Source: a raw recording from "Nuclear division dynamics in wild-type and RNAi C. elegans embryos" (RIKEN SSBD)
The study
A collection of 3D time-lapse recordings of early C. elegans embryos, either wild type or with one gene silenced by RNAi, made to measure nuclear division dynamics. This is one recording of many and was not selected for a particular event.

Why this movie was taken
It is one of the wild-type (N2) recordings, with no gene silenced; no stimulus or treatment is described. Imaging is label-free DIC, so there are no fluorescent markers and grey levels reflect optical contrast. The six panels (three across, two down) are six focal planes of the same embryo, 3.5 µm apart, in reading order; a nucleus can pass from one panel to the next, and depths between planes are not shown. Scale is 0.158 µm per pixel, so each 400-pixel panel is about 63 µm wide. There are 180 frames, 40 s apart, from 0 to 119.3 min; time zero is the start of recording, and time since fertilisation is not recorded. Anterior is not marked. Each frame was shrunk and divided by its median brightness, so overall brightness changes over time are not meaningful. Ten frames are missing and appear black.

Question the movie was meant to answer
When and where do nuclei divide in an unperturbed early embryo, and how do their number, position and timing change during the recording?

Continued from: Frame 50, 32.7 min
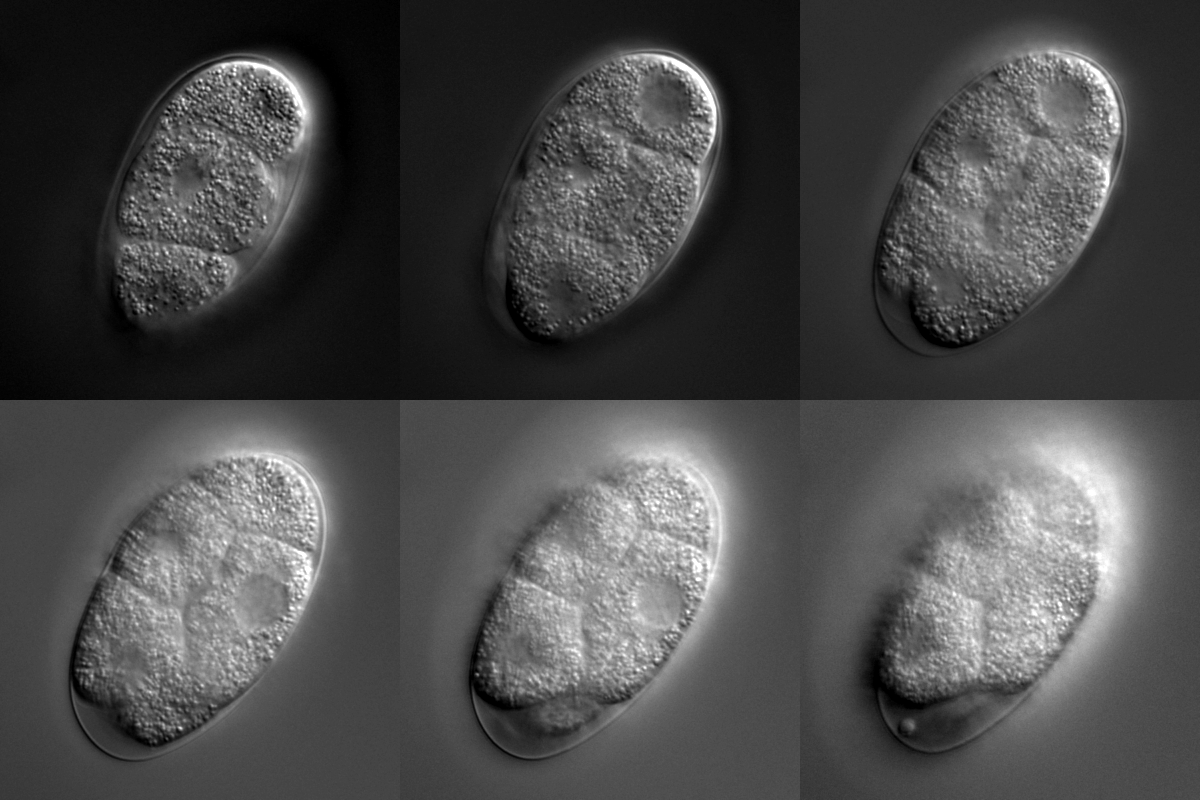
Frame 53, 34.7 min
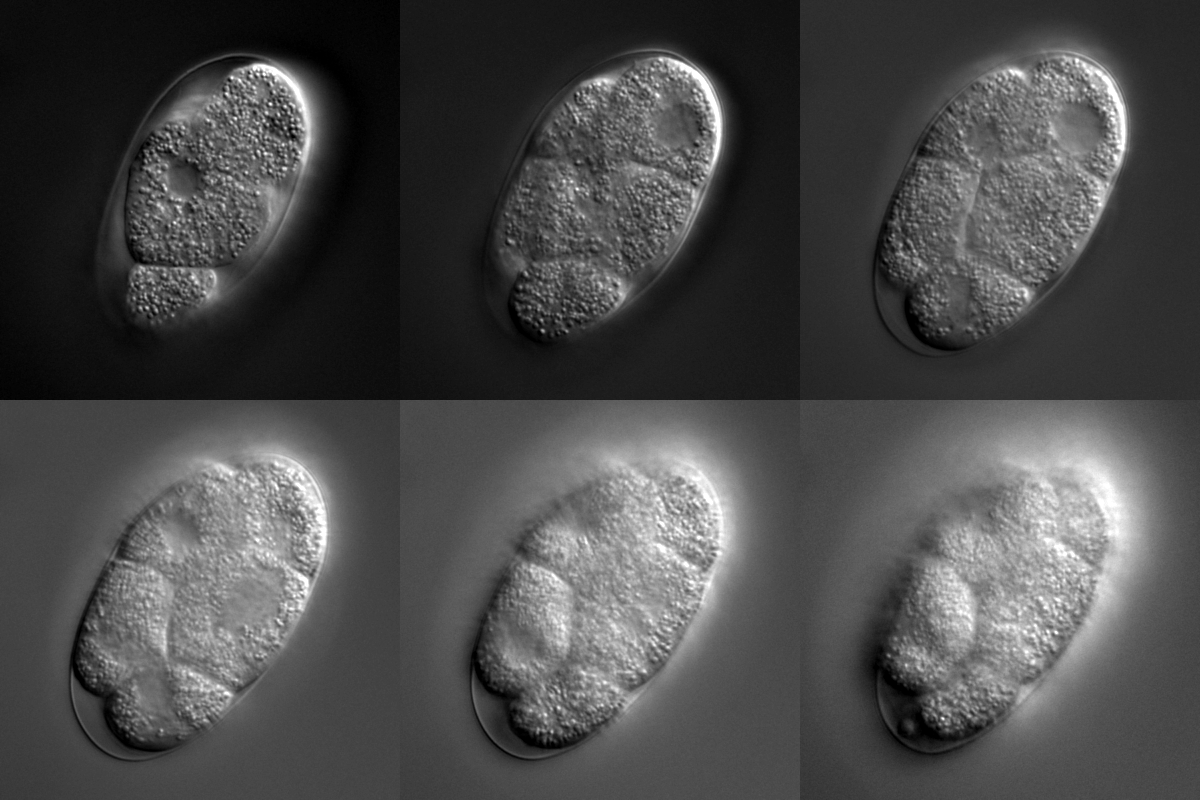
The embryo is reaching the six-cell stage as the AB daughters leave mitosis and EMS enters it. Distinct clear discs now mark probable reforming nuclei in all four AB granddaughters: probable ABal at the anterior tip in the third and fourth planes, its sister ABar in the fifth, and ABp's daughters in the first and fourth. The anterior notch between ABal and ABar deepens, supporting separation along a skewed axis, though bridges between sisters could persist.

EMS's nucleus is crisp at 33.3 min, blurs by 34.0 and is only a poorly bounded clear zone at 34.7, which suggests envelope breakdown, a few minutes after AB's. P2 keeps a clear, bounded nucleus, so it still lags, as lineage-specific cell-cycle control would predict.

P2 rounds and shifts slightly into later planes, taking up some of the posterior gap there, probably as dividing AB cells push within the shell. Because this reverses P2's earlier small shift in depth, that movement looks more like a transient displacement than steady whole-embryo turning.

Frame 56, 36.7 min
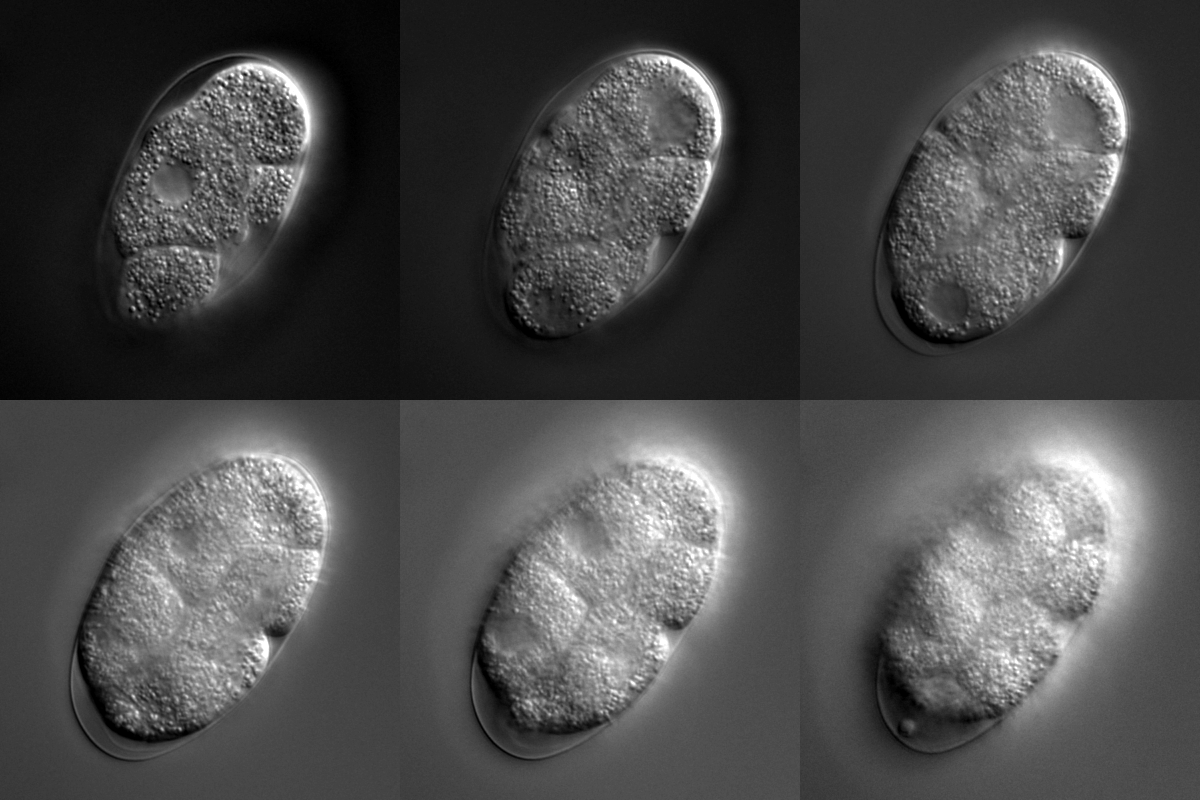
EMS has probably reached cytokinesis about two to three minutes after its envelope broke down, while P2 remains in interphase. Between 36.0 and 36.7 min a deep notch opens in EMS's outer flank, anterior to its earlier border with P2. A furrow there would part future MS, beside the ABa daughters, from future E, beside P2, but no complete boundary is visible and a shifted EMS–P2 border remains possible. Other work shows that Wnt and Src signals from P2 orient EMS's spindle along the anterior–posterior axis and specify E as gut founder; those signals are not visible here.

P2's nucleus is clearer and still bounded in the second and third planes, supporting its lag. ABal's and one ABp daughter's nuclei swell, as expected during renewed interphase import. The anterior dent between ABal and ABar and the groove between the other ABp daughter and P2 flatten by 36.0 min, probably as cortical tension falls and adhesion packs the cells together.

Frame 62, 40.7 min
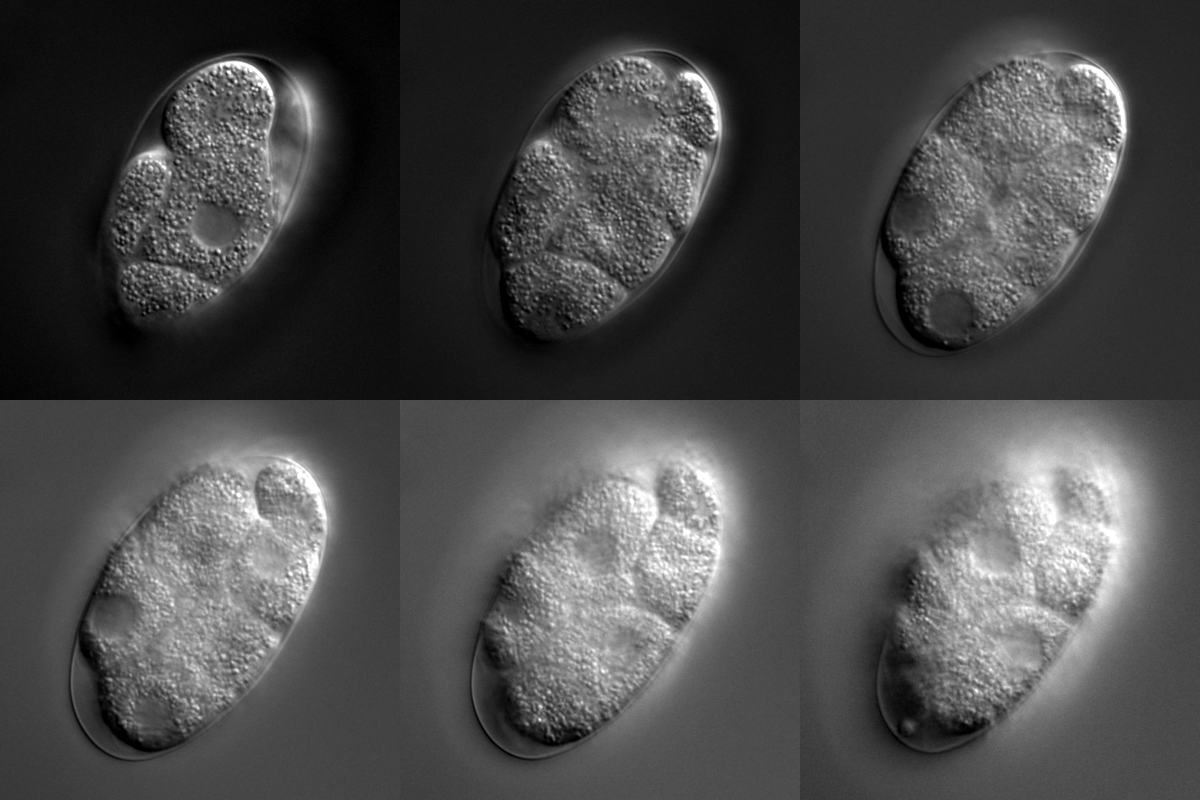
The embryo is reaching the eight-cell stage as P2 completes its delayed division, about three minutes after EMS. P2's nucleus loses its sharp edge by 38.0 min, suggesting envelope breakdown, and a posterior notch appears by 39.3 min. By 40.7 min a boundary through several planes separates a small, rounded cell beside E, probably the germline daughter P3, from a larger cell beside the ABp daughters, probably C. This fits PAR-dependent unequal division; in other work, contact with EMS helps place P3 next to future gut.

EMS's notch was indeed a furrow: separate E and MS cells emerge with reforming nuclei. The AB granddaughters' nuclei remain bounded, in interphase.

Mostly after 39.3 min, the embryo appears to roll about its long axis. The superficial ABp daughter shifts toward the E–MS flank, E leaves the first plane, and probable ABar rises from the fifth into the third and fourth. This revives the turning discounted at 34.7 min; dividing cells pushing within the shell may drive it.

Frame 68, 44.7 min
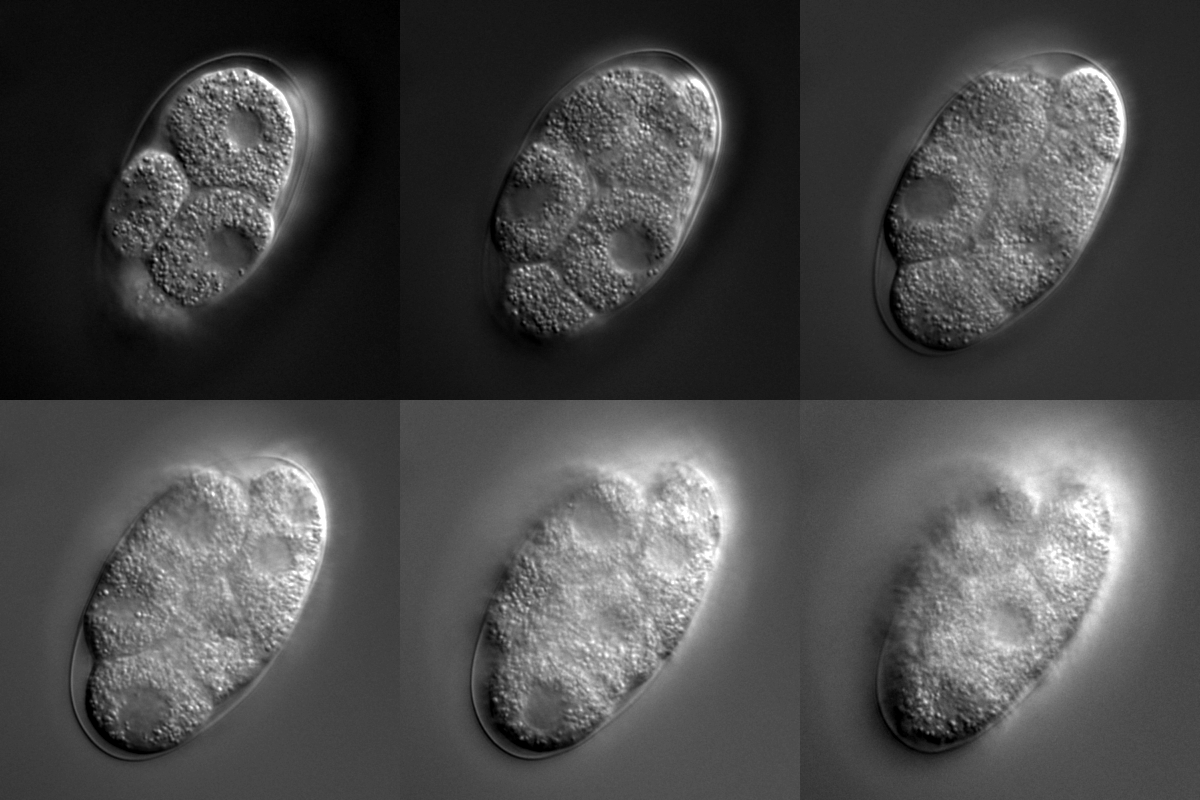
The eight-cell embryo spends this interval in interphase, with no new cleavage visible, while P2's daughters rebuild and the AB lineage approaches its next mitosis. Probable C shows only a poorly bounded clear zone until 41.3 min, then a distinct small nucleus by 42.7 min, as expected for envelope reassembly and import. Its boundary with the neighbouring ABp daughter sharpens by 42.0 min, and P3 flattens from a ball into broader contacts, probably through falling cortical tension and adhesion.

The AB nuclei are larger than those of C and E and still bounded. By 44.7 min one ABa daughter and the superficial ABp daughter have rounded, with clefts between them, probably reflecting premitotic cortical tension.

The roll continues: that ABa daughter's nucleus moves toward the first planes, the superficial ABp nucleus moves deeper, and the anterior-tip nucleus shifts from the third plane into the fourth and fifth. This persistence argues against a brief displacement caused by P2's furrow alone.

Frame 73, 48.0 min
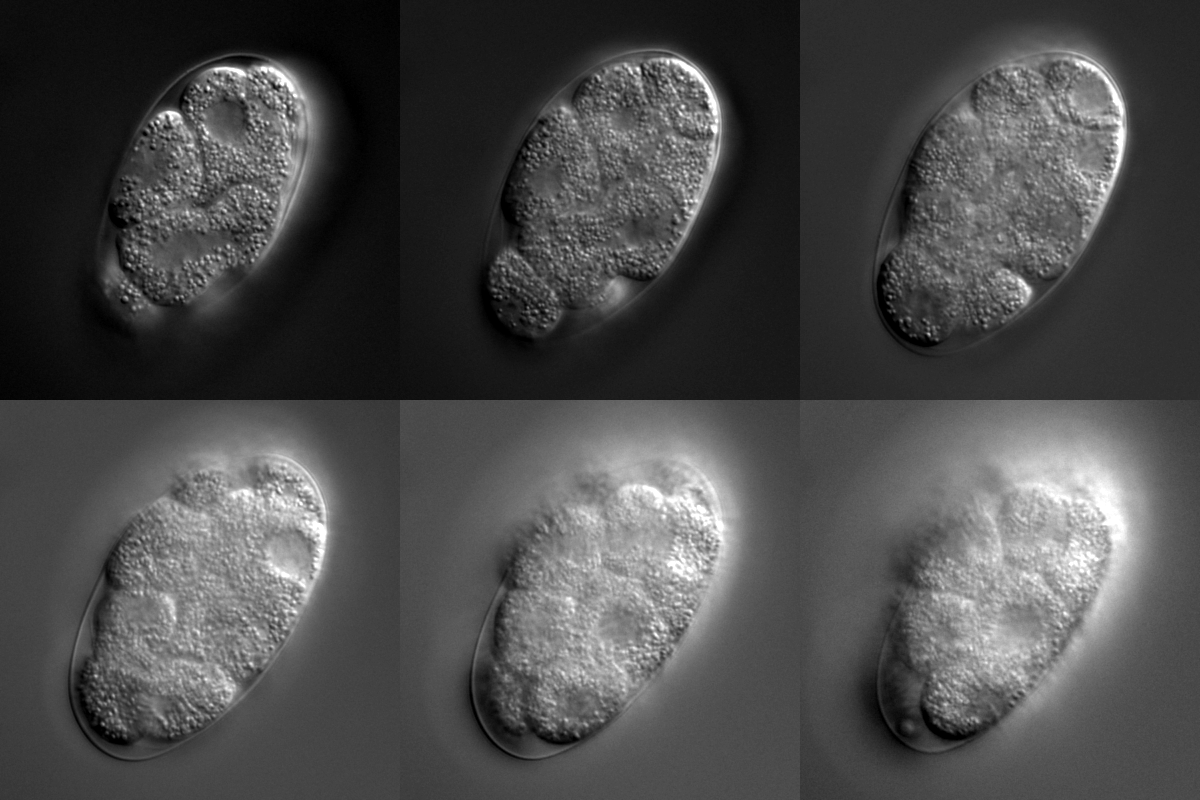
The embryo is moving from eight cells toward twelve as the four AB granddaughters go through mitosis almost together. The superficial ABp daughter, beside probable C in the first planes, loses its crisp nuclear edge by 46.0 min. Its clear zone stretches along the cell by 47.3, suggesting spindle elongation, and at 48.0 a waist is only starting to pinch it, so its cytokinesis is still under way. The anterior-tip cell, probably ABal, lags slightly: its nucleus is still visible at 46.0 min, gone by 47.3, and a cleft indents the tip at 48.0. A third cell, probably ABar, now has clear zones in both early and later planes, fitting division partly through depth. New borders among the deep ABp cells suggest cleavage there too, although complete abscission cannot be judged.

Probable C, E and MS keep bounded nuclei, and those of C and E enlarge, consistent with continuing interphase import. The AB lineage therefore keeps its lead, as expected from inherited differences in cell-cycle regulators. P3 shows no division. As the AB daughters round and separate, they spread into the anterior shell space and open new clefts, probably through renewed cortical tension.

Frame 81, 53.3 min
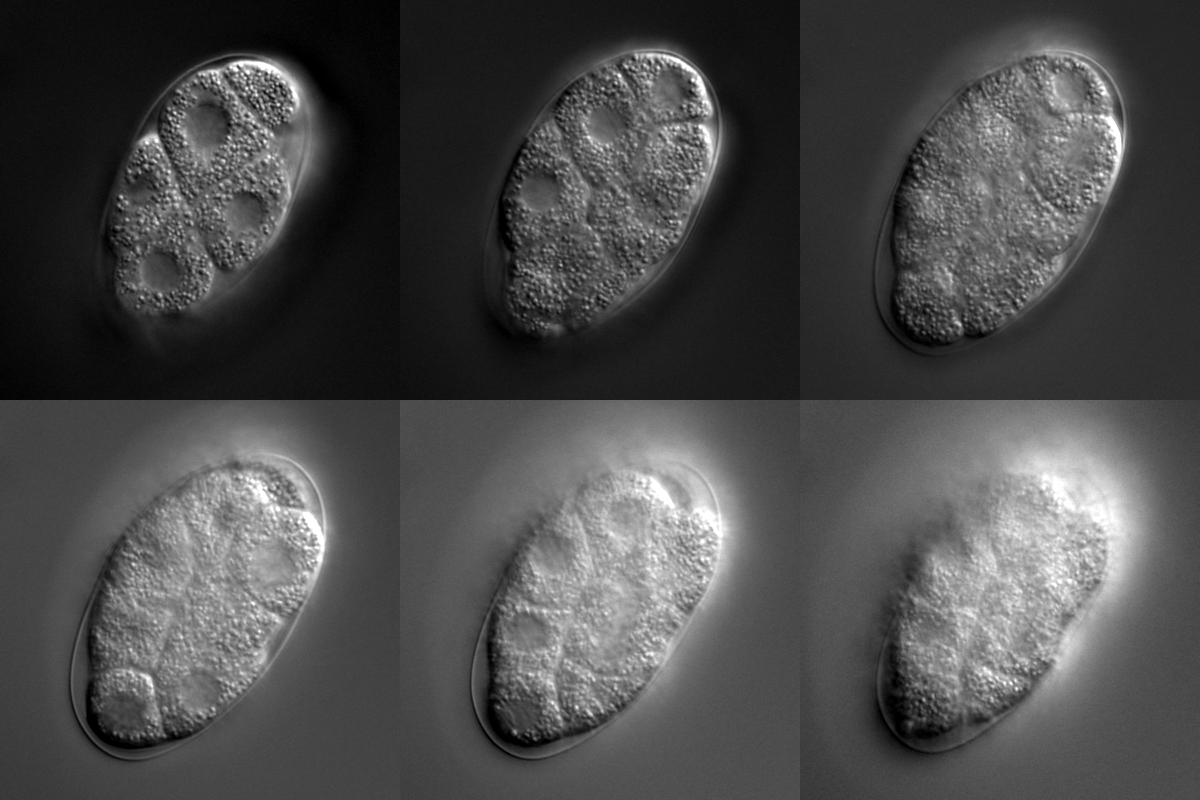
The embryo has reached the twelve-cell stage, and its eight AB cells have left mitosis and returned to interphase. ABal's cleft becomes a full boundary through the anterior tip by 50.0 min. The superficial AB cell that still had a stretched clear zone at 48.0 min is now two cells. Their clear patches become bounded nuclei between about 50.0 and 52.7 min, as expected for envelope reassembly and import. The deep AB daughters' nuclei emerge on a similar schedule, so the lineage remains roughly synchronous.

C's nucleus stays bounded and enlarges to about 7–8 µm, P3's is now crisp, and E's persists. MS's clear zone is more poorly bounded, perhaps approaching mitosis or partly out of focus. None of these four cells shows a furrow.

Anterior bulges flatten as cortical tension probably relaxes. P3 moves into earlier planes, as do E and one AB daughter slightly, opening a gap at the deep posterior. This suggests local repacking or a partial reversal of the earlier roll.

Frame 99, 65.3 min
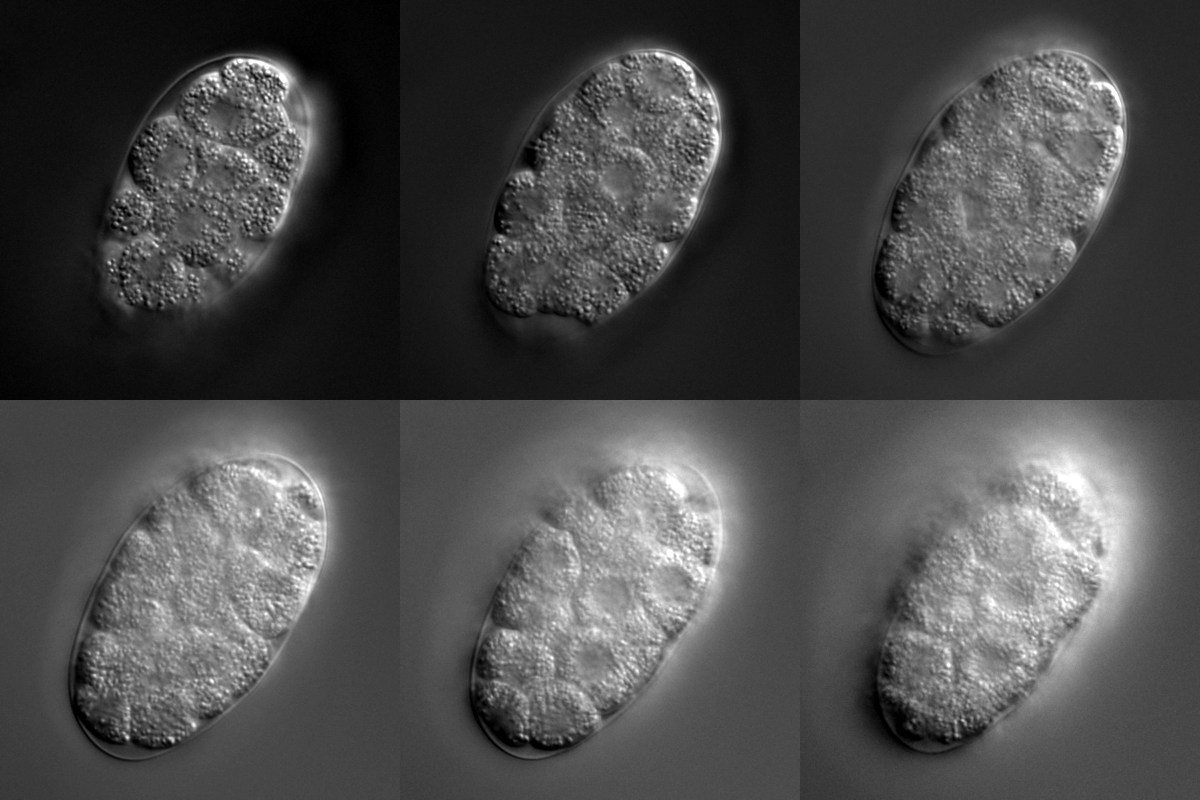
The embryo runs two staggered rounds of mitosis, leaving the twelve-cell stage and heading toward about 24 cells. The non-AB founders go first. On the deep ventral flank a notch opens at 54.0 min and a boundary crosses the site of MS's former nucleus by 54.7, fitting MS division. E, just posterior, loses its nucleus as a second notch opens at 55–57, and two daughters with nuclei lie there by 58–60. In the first planes, probable C at the posterior loses its envelope at about 57–58; a clear spindle strip stretches along it at 58.0, and by 60.0 a furrow has parted a rounded posterior daughter from a wedge-shaped anterior sister.

The AB cells keep bounded nuclei until about 63.3. By 65.3 these have gone or become patchy in smaller rounded cells, including the two ABal daughters at the anterior tip, so this is probably the fourth AB round. Earlier AB rounds came near 19, 32 and 47 min, so the cycle is lengthening. In other work, AB cycles lengthen as cell volume falls (PMC4309120).

Probable P3, at the posterior tip, has a patchy nucleus at 64.0 and a clear strip by 65.3, suggesting mitosis about 25 min after P2's.

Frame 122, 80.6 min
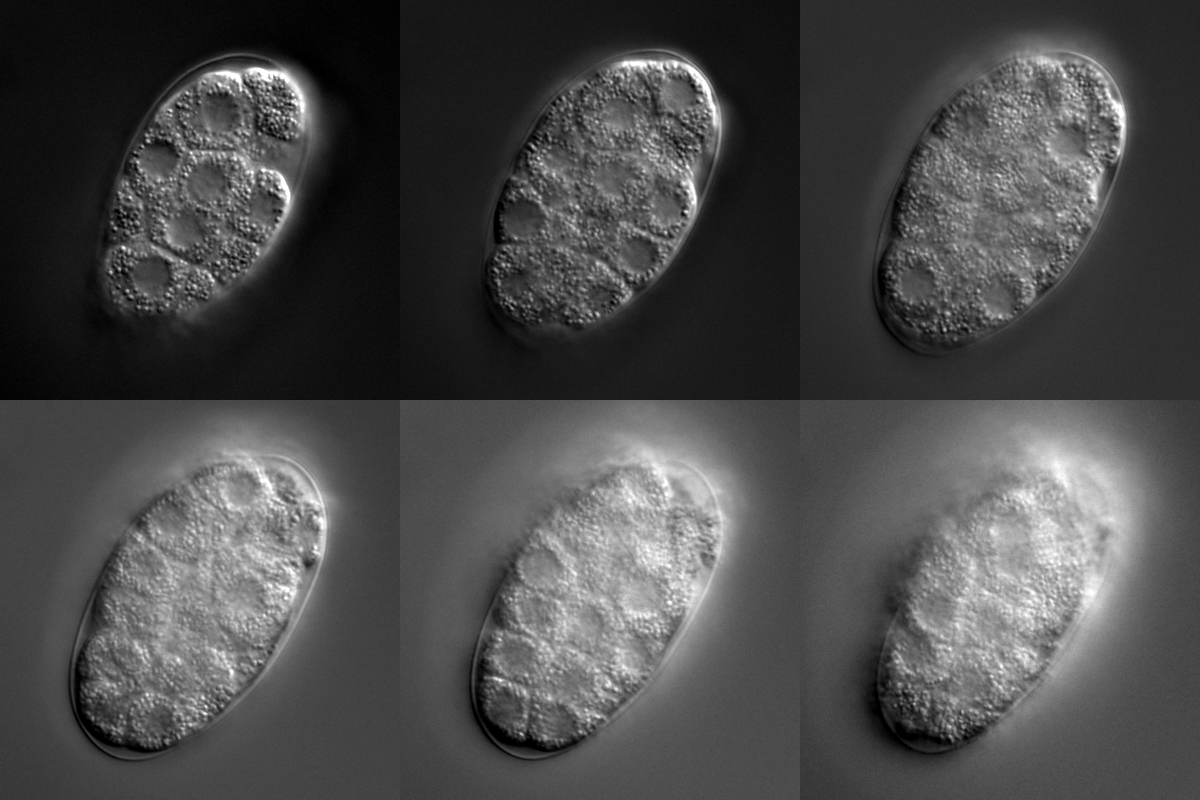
The embryo finishes the fourth AB round and then stays mostly in interphase, while P3 and the MS daughters divide, bringing it to about 26 cells. Between about 66 and 68 min a furrow parts P3 at the posterior tip: one daughter, probably D, bulges into the first planes, while the other, probably P4, lies against an E daughter. AB clear patches become bounded nuclei by 68.0–70.6, then swell to nearly 7 µm and stay crisp at 80.6. At the anterior tip two AB cells close the notch between them, and their nuclei move about one plane deeper.

On the ventral flank, the two MS daughters lose their nuclei by 73.3, and new boundaries cut them by 74.7, about 20 min after MS divided. The deep notch between them and an E daughter is prominent then and flattens by 80.6. The E daughters keep crisp nuclei, as expected: in other work their cycle lasts 40–42 min, against 22–24 for MS daughters (PMC4152275). The anterior E nucleus starts to shift from the fifth plane into the fourth, possibly the start of internalisation, which begins at this cell number in other work (PMC3583717).

A posterior cleft widens beside D as its C neighbour swells and rounds, possibly as premitotic tension rises.

